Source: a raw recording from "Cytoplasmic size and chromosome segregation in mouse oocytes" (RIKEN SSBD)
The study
The authors artificially halve or double the cytoplasm of mouse oocytes, film controls alongside, and test whether cytoplasmic size affects the acentrosomal spindle, the chromosomes and the control of anaphase entry in meiosis I.

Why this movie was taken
It is one of many recordings made to compare oocytes of different cytoplasmic size. Whether this oocyte is halved, doubled or a control was not recorded. Left panel: confocal fluorescence, a maximum projection of 11 planes 4 µm apart; green (EGFP) is probably spindle microtubules and magenta (mCherry) probably chromosomes, both inferred because the archive names no markers. Right panel: transmitted light, middle plane only. 0.119 µm per pixel, field 53 µm. 200 frames, about 5.04 min apart, 0 to 1003 min; 22 are missing and black. The stage at the first frame is not recorded. Jumps of the whole field are probably the microscope re-centring. Projection hides depth; images are smoothed, gamma 0.8, with fixed contrast per channel, so a weak channel can show mostly background. Bleaching is uncorrected. It may be uneventful.

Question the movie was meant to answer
How do the spindle and chromosomes behave over time in this oocyte, for comparison with oocytes of other cytoplasmic sizes?

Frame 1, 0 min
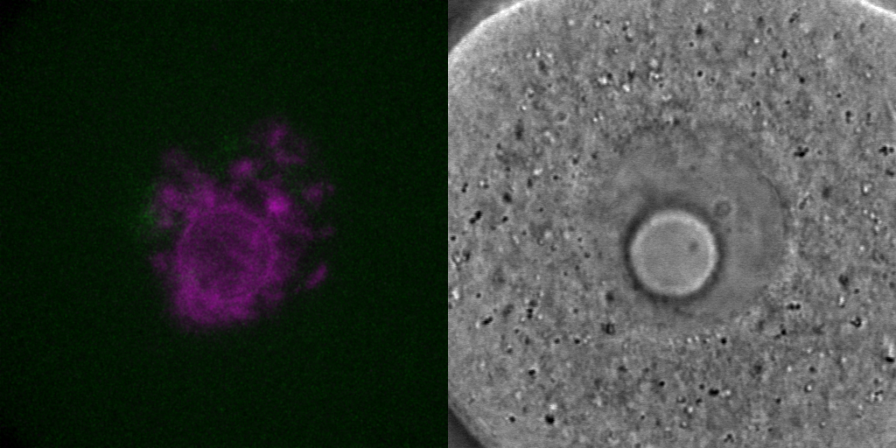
This is a fully grown mouse oocyte still in prophase I arrest, or just leaving it: the germinal vesicle, its large nucleus, fills a smooth, granule-free area about 22 µm wide around a round, 10 µm nucleolus. The chromosome marker (probably a histone-mCherry) rims that nucleolus and spreads as clumps through the nucleoplasm. A chromatin rim is typical of the "surrounded nucleolus" state, which in other work goes with transcriptional silence and competence to mature. The envelope edge is distinct on one side and vaguer elsewhere, so breakdown may be near, but I can't call it started.

Normally, rising Cdk1 activity dissolves the envelope and condenses the paired homologues. Without centrosomes, many microtubule-organizing centres and chromatin-driven nucleation build a ball of microtubules that becomes bipolar over hours. The checkpoint delays APC/C until kinetochores attach, then homologues separate and a polar body forms. Cytoplasmic volume could change this by diluting nuclear factors and checkpoint signal, or by scaling the spindle.

No spindle exists yet; the presumed microtubule reporter gives only faint patches beside the nucleus, possibly early organizing centres. The cortex curves just beyond the field, suggesting a diameter of roughly 65–70 µm, which does not settle whether this oocyte was manipulated.

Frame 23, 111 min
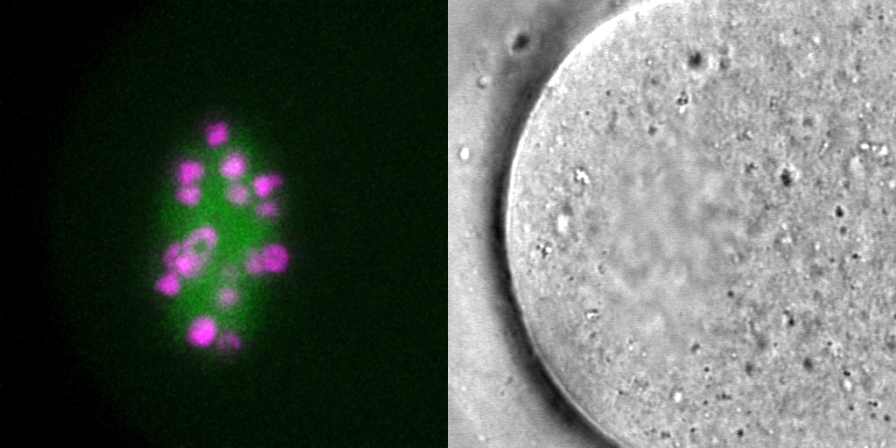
The oocyte has resumed meiosis and reached prometaphase I. Its nucleus was whole at 35 min, with the nucleolus round and the microtubule reporter excluded, so the vague edge at 0 min was probably focus. By 40 min the reporter has entered and the nucleolus has collapsed, which places envelope breakdown between those frames and fits Cdk1 activation.

The condensing chromatin is then drawn into a tight cluster, from about 18 µm wide at 40 min to 14 µm at 60 min, largely around the former nucleolus. Microtubules build up sharply around it between 50 and 60 min, as expected if chromatin and organizing centres nucleate them.

The cluster opens again: its chromosomes span about 20 µm at 76 min, 25 µm at 91 min and 26–27 µm now. Microtubule growth and motor sliding probably push it apart, though rotation in projection could contribute. Chromosomes lie mainly around the surface and at both ends, not on a plate, so poles are unproven. One chromatin body forms a ring, perhaps a ring bivalent or chromatin left from the nucleolar rim.

The assembly's centre was about 27 µm from the nearest cortex at 71 min and is now 19 µm. That suggests early migration, unless the whole oocyte has rolled.

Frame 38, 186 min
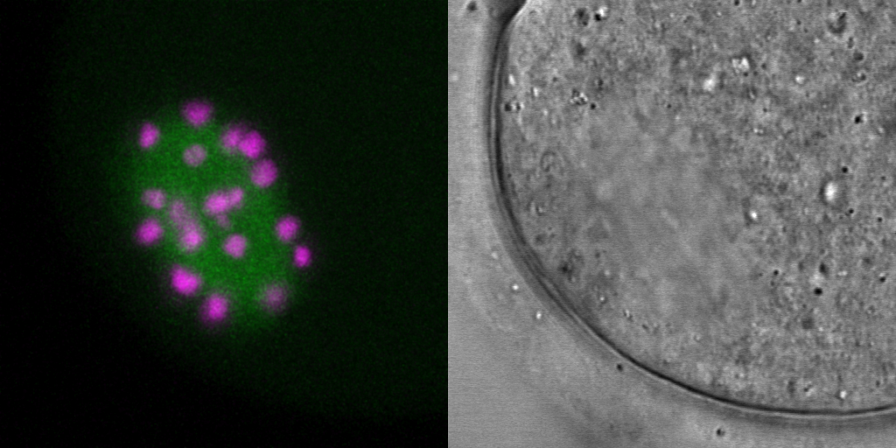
The oocyte remains in prometaphase I, still searching for a spindle axis. Its microtubule mass rounds up, from about 24 × 13 µm at 111 min to 22 × 17 µm by 161 min, then lengthens again to about 26 × 16 µm, without clear bundles or poles. In other mouse oocytes the early mass makes several attempts at bipolarity before one holds (PMC7253481), and this may be such an attempt, though rotation in projection could also change its outline.

The chromosomes spread more evenly over it: their array goes from roughly 26 × 15 µm to 22 × 22 µm by 161 min, then 25 × 20 µm. About 17–18 chromatin bodies can now be resolved, close to the 20 bivalents expected, since some overlap. Many sit at the outline of the mass, probably pushed outward by chromokinesins and growing microtubules; in other mouse oocytes, such a surface arrangement precedes congression. The ring-shaped body persists until 136 min and then appears rod-like, either stretched or turned edge-on.

The assembly's centre lies about 15 µm from the nearest cortex, against 19 µm at 111 min. Most of this approach was over by about 160 min. It fits migration, but rolling of the oocyte could mimic it. No plate or segregation appears.

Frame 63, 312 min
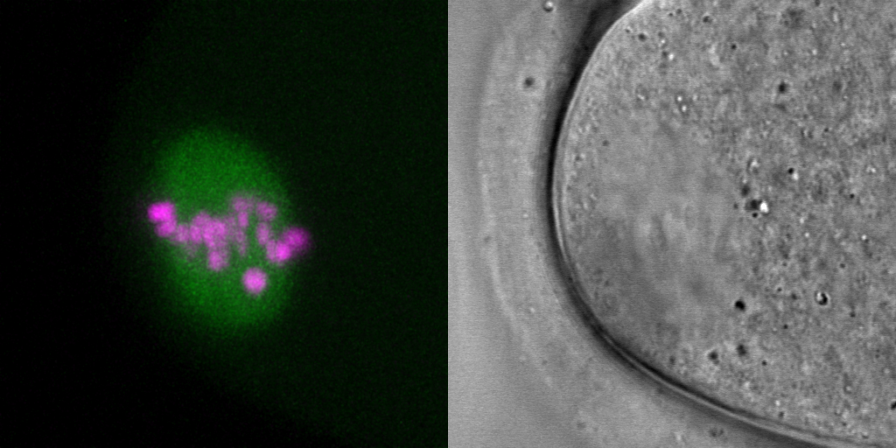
The oocyte has built a bipolar spindle and is congressing its bivalents to the equator, reaching late prometaphase I or near-metaphase. By 227 min, about 3.1 h after envelope breakdown, chromosome-free microtubule caps lie on both sides of a loose belt, so the mass has gained an axis, probably as kinesin-5 and organizing-centre sorting push like poles apart. The chromosomes' axial spread falls from about 25 µm to 16 µm by 227 min and 9 µm at 292 min. The barrel, about 24 × 16 µm, keeps broad ends, common in acentrosomal spindles.

Some bivalents become elongated along the axis, suggesting biorientation and tension. Alignment remains fragile: one lies far toward a pole from 252 to 267 min, none clearly at 292 min, and at 312 min one sits on the opposite side. It may have lost an attachment during Aurora-dependent correction, or have been hidden in projection.

The spindle now lies about 13 µm from the cortex, strengthening the case for slow migration. No anaphase appears.

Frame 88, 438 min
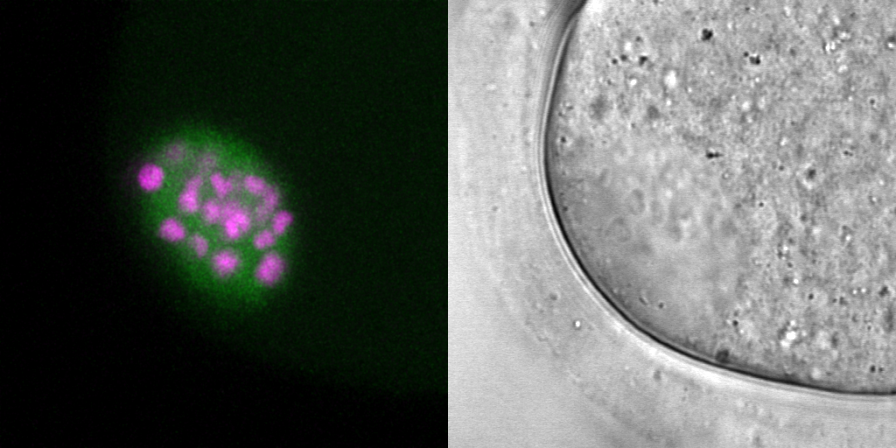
The oocyte remains in late prometaphase or metaphase I, and its spindle has probably turned so that we now look partly along its axis. Until 353 min the bivalents hold a belt between two microtubule caps. The stray seen at 312 min shows again from 323 to 338 min and rejoins the belt by about 343 min, consistent with a corrected attachment.

By 373 min the belt opens into an oval of discrete bodies, now about 20 × 12 µm, and stays open through 438 min. A ring- or disc-like plate seen obliquely would look this way: its length matches the former belt's 19 µm, many bivalents appear rounder as if end-on, the microtubule outline shortens from about 23 to 20–22 µm, and more chromosome-like outlines lie in the single transmitted-light plane. Uneven actin and myosin forces could tilt the spindle, or the whole oocyte may have rotated. Real loss of alignment remains possible, because projection hides depth.

The spindle centre is now roughly 11–12 µm from the nearest visible cortex, compatible with slow migration. No separating chromosome sets or polar body appear, so anaphase remains undetected about 6.7 h after envelope breakdown.

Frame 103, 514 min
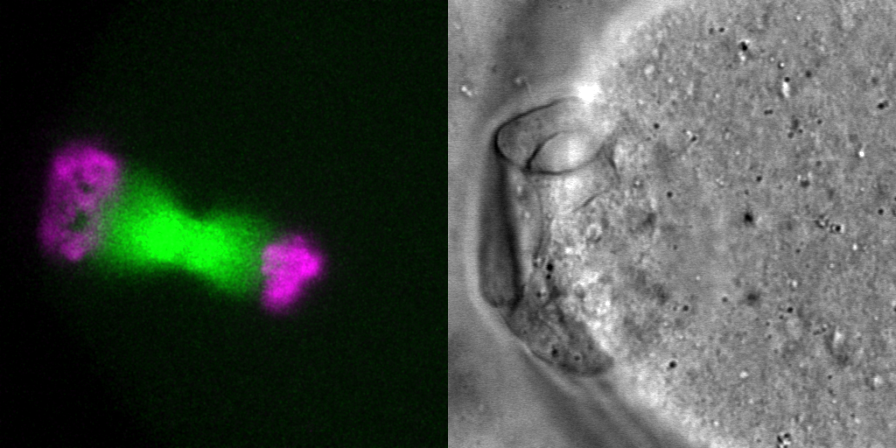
The oocyte has completed homologue segregation and is extruding its first polar body. The bivalents are still whole at 479 min; at 484 min smaller, more numerous bodies replace them, many as close pairs, so homologues are separating, probably along our line of sight. Anaphase therefore starts about 7.3–7.5 h after envelope breakdown, presumably as APC/C releases separase to cut arm cohesin. This favours the oblique plate over lost alignment.

By 504 min two sets lie roughly 12 µm apart in side view, and by 514 min about 26 µm, through elongation plus turning of spindle or oocyte. The microtubule reporter brightens strongly between them, consistent with antiparallel midzone bundling, though orientation and depth could contribute.

The adjoining cortex bulges and folds from 489 min. In other mouse oocytes the fall in Cdk1 at anaphase triggers formin-driven actin assembly that pushes the spindle into the cortex and makes it protrude (PMC6168559); local actomyosin contraction could add to this. At 514 min the outer set occupies this protrusion and the midzone narrows, suggesting furrow ingression; complete abscission is not shown. No laggard is visible, but chromosome numbers cannot be checked.

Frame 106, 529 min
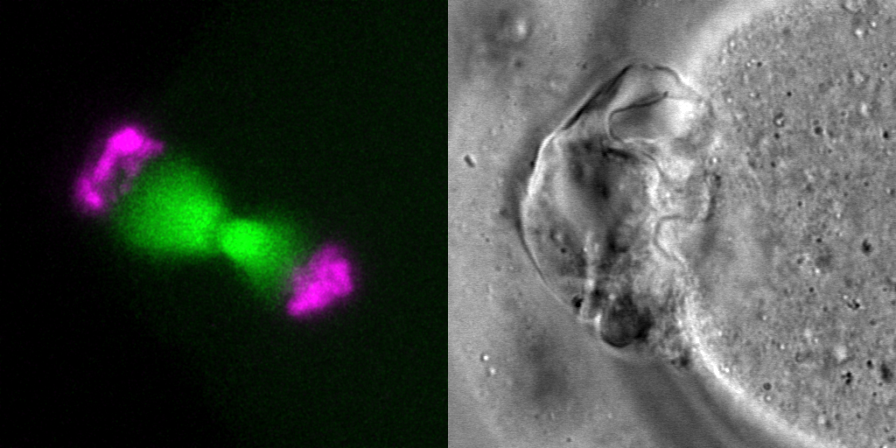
The oocyte is now in late anaphase to telophase I, with cytokinesis pinching the central spindle in two. The microtubule waist narrows steadily from roughly 6 µm to about 4 µm and lies beside the infolding cortex between polar body and oocyte. This fits a RhoA-driven actomyosin ring compacting midzone bundles towards a midbody. The thin, dim line across the waist could be a dense midbody core or simply little remaining bridge; abscission is not shown.

Elongation has almost stopped: the chromosome sets are about 26 µm apart at 514 min and 28 µm now, so furrowing outlasts most of their separation. The outer set changes from an open oval to a slimmer bar, probably as it turns edge-on, while the whole spindle axis tilts about 10°.

The polar body fills from a flattened, folded lobe into a rounder dome, probably as furrow contraction and cytoplasmic flow push material outward. No chromatin bridge or laggard is evident.

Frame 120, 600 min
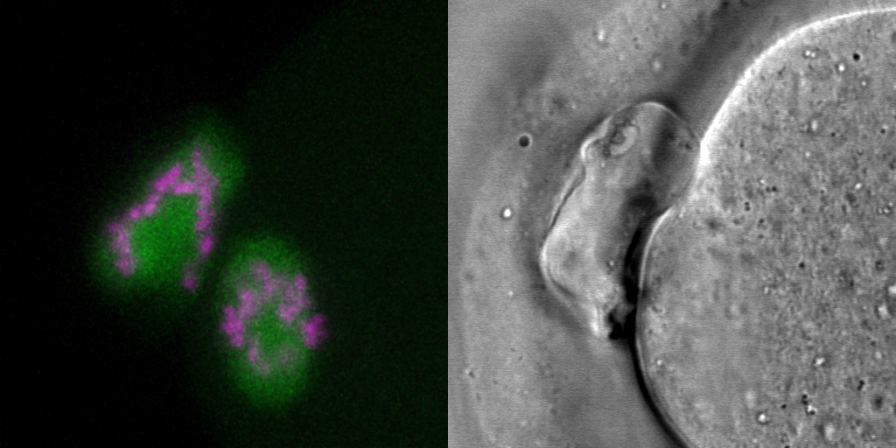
The oocyte has dismantled its anaphase spindle and is entering meiosis II, with its retained chromosomes now in prometaphase II. The waist thins from about 4 µm at 529 min to 2–3 µm by 554 min and to a thread by 565 min, and the bridge is gone by about 575 min, too abruptly for bleaching to explain. A narrow dim gap persists at the waist until 554 min, favouring a dense midbody core that excludes the reporter. A clear cleft now separates most of the polar body from the oocyte, but final membrane abscission is unresolved.

The chromosome sets stay about 28–29 µm apart until 554 min, then approach to about 16–17 µm, probably as the stiff midzone disappears, the polar body changes shape and the new spindle assembles.

The two halves behave differently. On the oocyte side the reporter falls to a low at about 575 min and then rises again around the retained chromosomes, which loosen from a compact plate into discrete dyads around a roughly 20 × 13 µm mass, so this is new assembly. No nucleus re-forms, consistent with Cdk1 reactivation without S phase. The polar body keeps its half of the anaphase spindle longer and brighter; it fades without a rise while the chromosomes form an arch around it, so it looks like a remnant rather than fresh assembly. No MII plate has formed.

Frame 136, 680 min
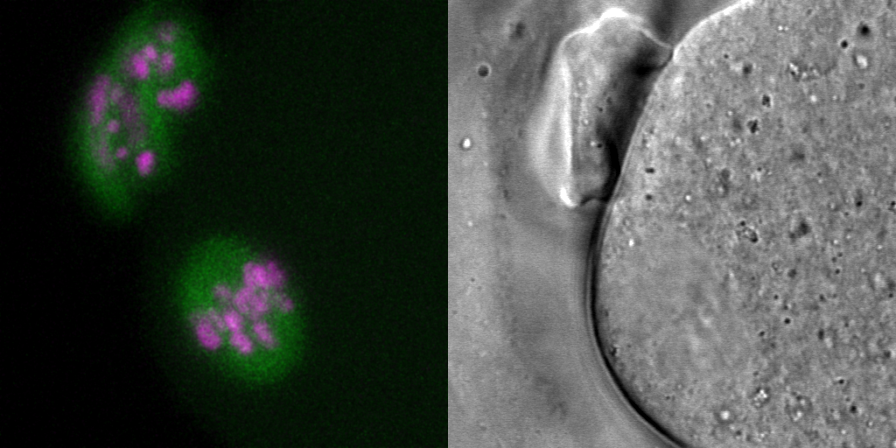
The oocyte has built a bipolar meiosis II spindle and is aligning its dyads, reaching late prometaphase II or near-metaphase. The chromosomes form an open ring at 615 min, then become a diagonal belt between two microtubule caps by 635–640 min. Thereafter the belt changes little, at roughly 12–13 µm across a broad-ended spindle about 18 µm long. Elongated dyads lie along the axis, suggesting sister-kinetochore tension. Some turning of the ring toward edge-on may contribute, but belt and caps appear about 1 h after the midzone vanished, against about 3.1 h from envelope breakdown in meiosis I. In other mouse oocytes meiosis II cytoplasm, with more Prc1, likewise bipolarizes spindles much faster (PMC7253481).

The polar body's chromosomes break from their arch into scattered clumps without a plate. The reporter now fills its whole outline diffusely, as expected once its half of the anaphase spindle has dissolved.

The polar body flattens along the oocyte, then shortens, while the sets move from 17 to about 28 µm apart. Polar-body sliding or spindle drift could explain this. The oocyte cortex is smooth beside it, favouring separation, though abscission remains unproven.

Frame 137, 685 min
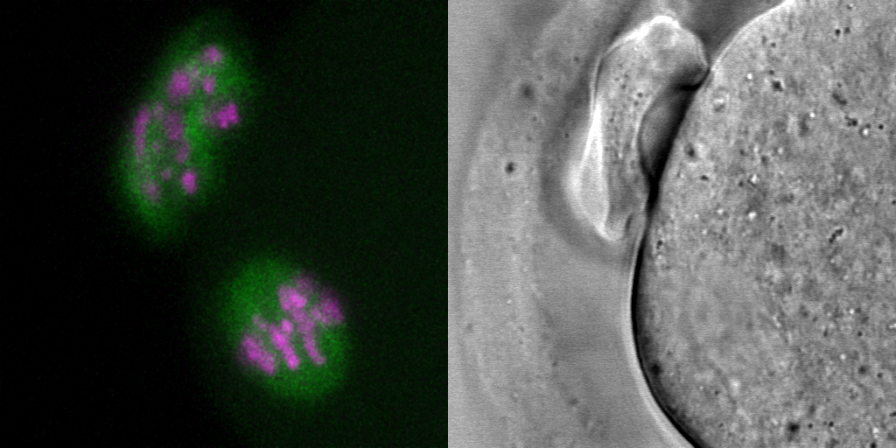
The oocyte keeps its meiosis II spindle near metaphase, and its dyads now look better bioriented. Several appear as distinct parallel rods, up to about 5 µm long, running from one microtubule cap toward the other. This fits opposing pull on sister kinetochores while centromeric cohesin holds them together, though a small turn of the spindle or two overlapping dyads could also make rods. The belt stays one group about 12–14 µm across, so sister separation is not seen. In other unfertilized mouse eggs, Emi2 restrains APC/C and arrests the cell here; that remains a prediction.

The spindle is still about 12 µm from the cortex and the two chromosome sets about 28 µm apart, so the shared shift of everything is re-centring, not migration. In this plane, a lens-shaped gap shows between the oocyte and the polar body's concave inner face, with contacts at both ends. This supports separation over most of the interface, but a focus change may have exposed the gap, and abscission stays unproven. The polar body's chromosomes remain scattered.

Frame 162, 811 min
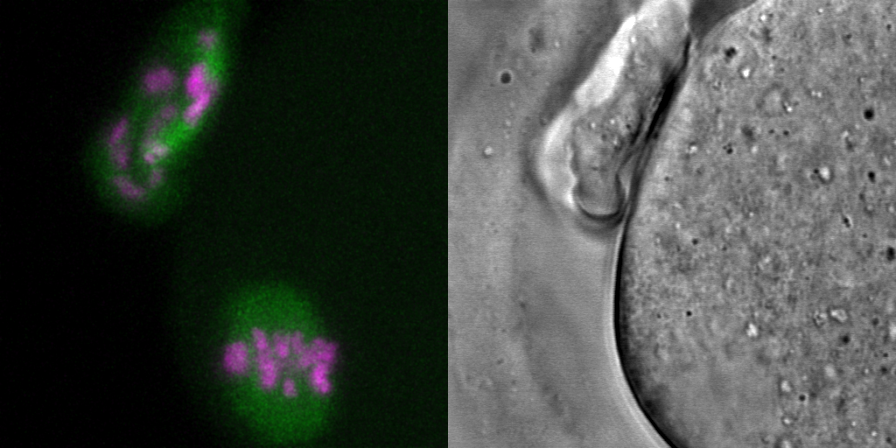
The oocyte is holding its meiosis II spindle at metaphase, now about 170 min after the belt first formed, without visible sister separation. This fits Emi2-dependent arrest but does not test it. The dyads alternate between a compact belt (706, 771, 811 min) and a wider, open array (726–746 and 791 min), always between two microtubule caps. Rocking of a disc- or ring-like plate in projection explains this better than repeated loss of alignment, although small chromosome oscillations may add to it.

The spindle axis turns by roughly 20°, bringing it nearly parallel to the nearby cortex; in other mouse eggs the metaphase II spindle is actively kept close and parallel to it (PMC8448345). The spindle stays about 10–12 µm from the cortex, so there is no clear migration.

In the polar body, the reporter gathers into a streak beside the chromosomes on its oocyte-facing side, already clear by 716 min and sharpest at about 780–790 min, when it is more than twice as bright as the surrounding polar body. That suggests microtubules are bundling there, though local thickness could contribute. Some of the polar body's chromatin lies in a thin curved band along its outer side; none forms a plate. The cleft to the oocyte narrows and reopens, leaving abscission unproven.

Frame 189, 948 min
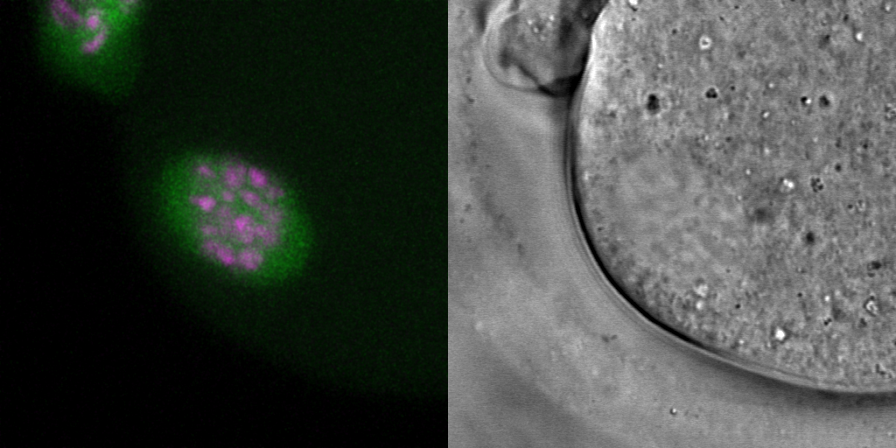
The oocyte stays at metaphase II, about 5 h after the belt first formed, while its spindle probably swings until we look nearly along its axis. The dyads open from a belt into a round array about 14–15 µm across by 902 min, when the microtubules barely extend past them. About 16–20 bodies can be resolved, and many appear together in the single transmitted-light plane, so a plate lying in that plane fits better than lost alignment. By 948 min microtubule caps reappear on opposite sides of a smaller oval array, suggesting a partial turn back toward side view, now along a different axis.

Cortical actomyosin forces or rotation of the whole oocyte could cause this. The spindle remains 11–12 µm from the cortex, so pivoting need not mean migration. No two sister sets appear, consistent with continued arrest.

The polar body's presumed microtubule streak shortens from about 837–867 min into a compact patch beside the chromosomes and dims only slightly, so some bundling seems to last, though turning could change its outline. Its chromosomes remain scattered.

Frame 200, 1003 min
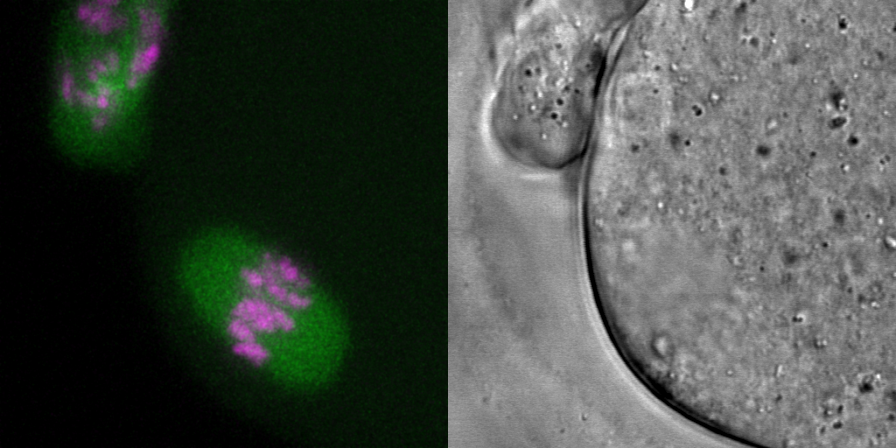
The oocyte is still at metaphase II in the last frame, about 6 h after its belt first formed, and its spindle has turned back to nearly side view. Between 948 and 983 min the oval dyad array narrows to a belt about 12–13 µm across and 7–9 µm deep, and changes little afterwards. Many dyads are rods along the spindle axis, as biorientation under tension would give. This supports my reading of the open array as an end-on plate rather than lost alignment.

The spindle's visible length grows from about 19 µm at 948 min to 22 µm. Less foreshortening explains part of this, but the spindle also measured only 18–19 µm when its belt was seen edge-on between 706 and 781 min, so a real lengthening of about 3 µm during the arrest is likely. Gaps run across the plate, not between two poleward sets, so sister separation is not seen, as expected if Emi2 holds APC/C in check.

The spindle lies parallel to the cortex, still about 12 µm away. The polar body keeps a compact bright patch of reporter, and its chromosomes remain scattered in clumps without a plate.

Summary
This mouse oocyte completed meiosis I, expelled a polar body and was still at metaphase II when recording ended. Its nucleus was intact at 35 min and had broken down by 40 min, presumably through rising Cdk1 activity. The chromatin first drew into a tight cluster, around which microtubules assembled by 60 min. Without centrosomes, they formed a changing mass with chromosomes spread over its surface, then a broad-ended bipolar spindle by 227 min. The bivalents gathered into a loose belt, with a stray at 312 min that rejoined it by about 343 min. From 373 min the belt opened into an oval, probably a plate seen obliquely.

Homologues separated between 479 and 484 min, 7.3–7.5 h after nuclear breakdown, presumably once APC/C released separase. The sets were about 26 µm apart by 514 min. Furrowing was narrowing the central spindle by 529 min, and it was gone by 575 min. The retained chromosomes formed no nucleus. They assembled a second bipolar spindle by 640 min and kept it until 1003 min without visible sister separation, consistent with Emi2-dependent arrest.

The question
The movie answers partly. It clearly gives this oocyte's sequence and timings: no spindle (0 min), bipolar spindle with imperfect alignment (312 min), segregated sets with a pinched midzone (529 min), and metaphase II (685 and 1003 min). The meiosis I spindle was about 24 × 16 µm. Its distance to the visible cortex fell from about 27 µm at 71 min to 15 µm by 160–190 min and 11 µm before anaphase, suggesting migration, though rolling of the oocyte could mimic it in projection.

Alignment just before anaphase is unresolved, because the plate was viewed obliquely. No laggard was evident, but chromosome numbers and correct segregation cannot be verified. The movie says nothing by itself about cytoplasmic size: the treatment is unknown. This oocyte's outline fits a diameter of about 65–71 µm at early stages, against roughly 54–60 µm for three others of the set, but those treatments are unknown too.

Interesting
1. The metaphase II spindle pivots without leaving its place. Its belt opens into a round array by 902 min and closes by 983 min, while the spindle stays 11–12 µm from the cortex. Uneven cortical actomyosin forces or whole-cell rotation could do this. I am fairly confident of the turning, not its cause. Three-dimensional tracking with cortical landmarks, then actin or myosin inhibition, would separate them.

2. The polar body's chromosomes stay in clumps, without a plate or visible nucleus, for hours (685 and 1003 min), yet the microtubule reporter gathers into a streak beside them by 716 min and a patch remains at the end. Its cytoplasm may remain M-phase-like and support bundling but not a stable spindle. The scattering is clear; the explanation is speculative. Organizing-centre, tubulin and Cdk1-activity imaging would test it.

3. The second spindle forms a belt about 1 h after the midzone disappears, against about 3.1 h from nuclear breakdown in meiosis I. Other mouse oocytes show the same contrast, where meiosis II cytoplasm has more factors such as Prc1 (PMC7253481); inherited microtubules could also help. Confidence in the size of the gain is low, because counting from anaphase gives about 2.6 h. Photoconverting spindle components before anaphase would reveal inheritance.

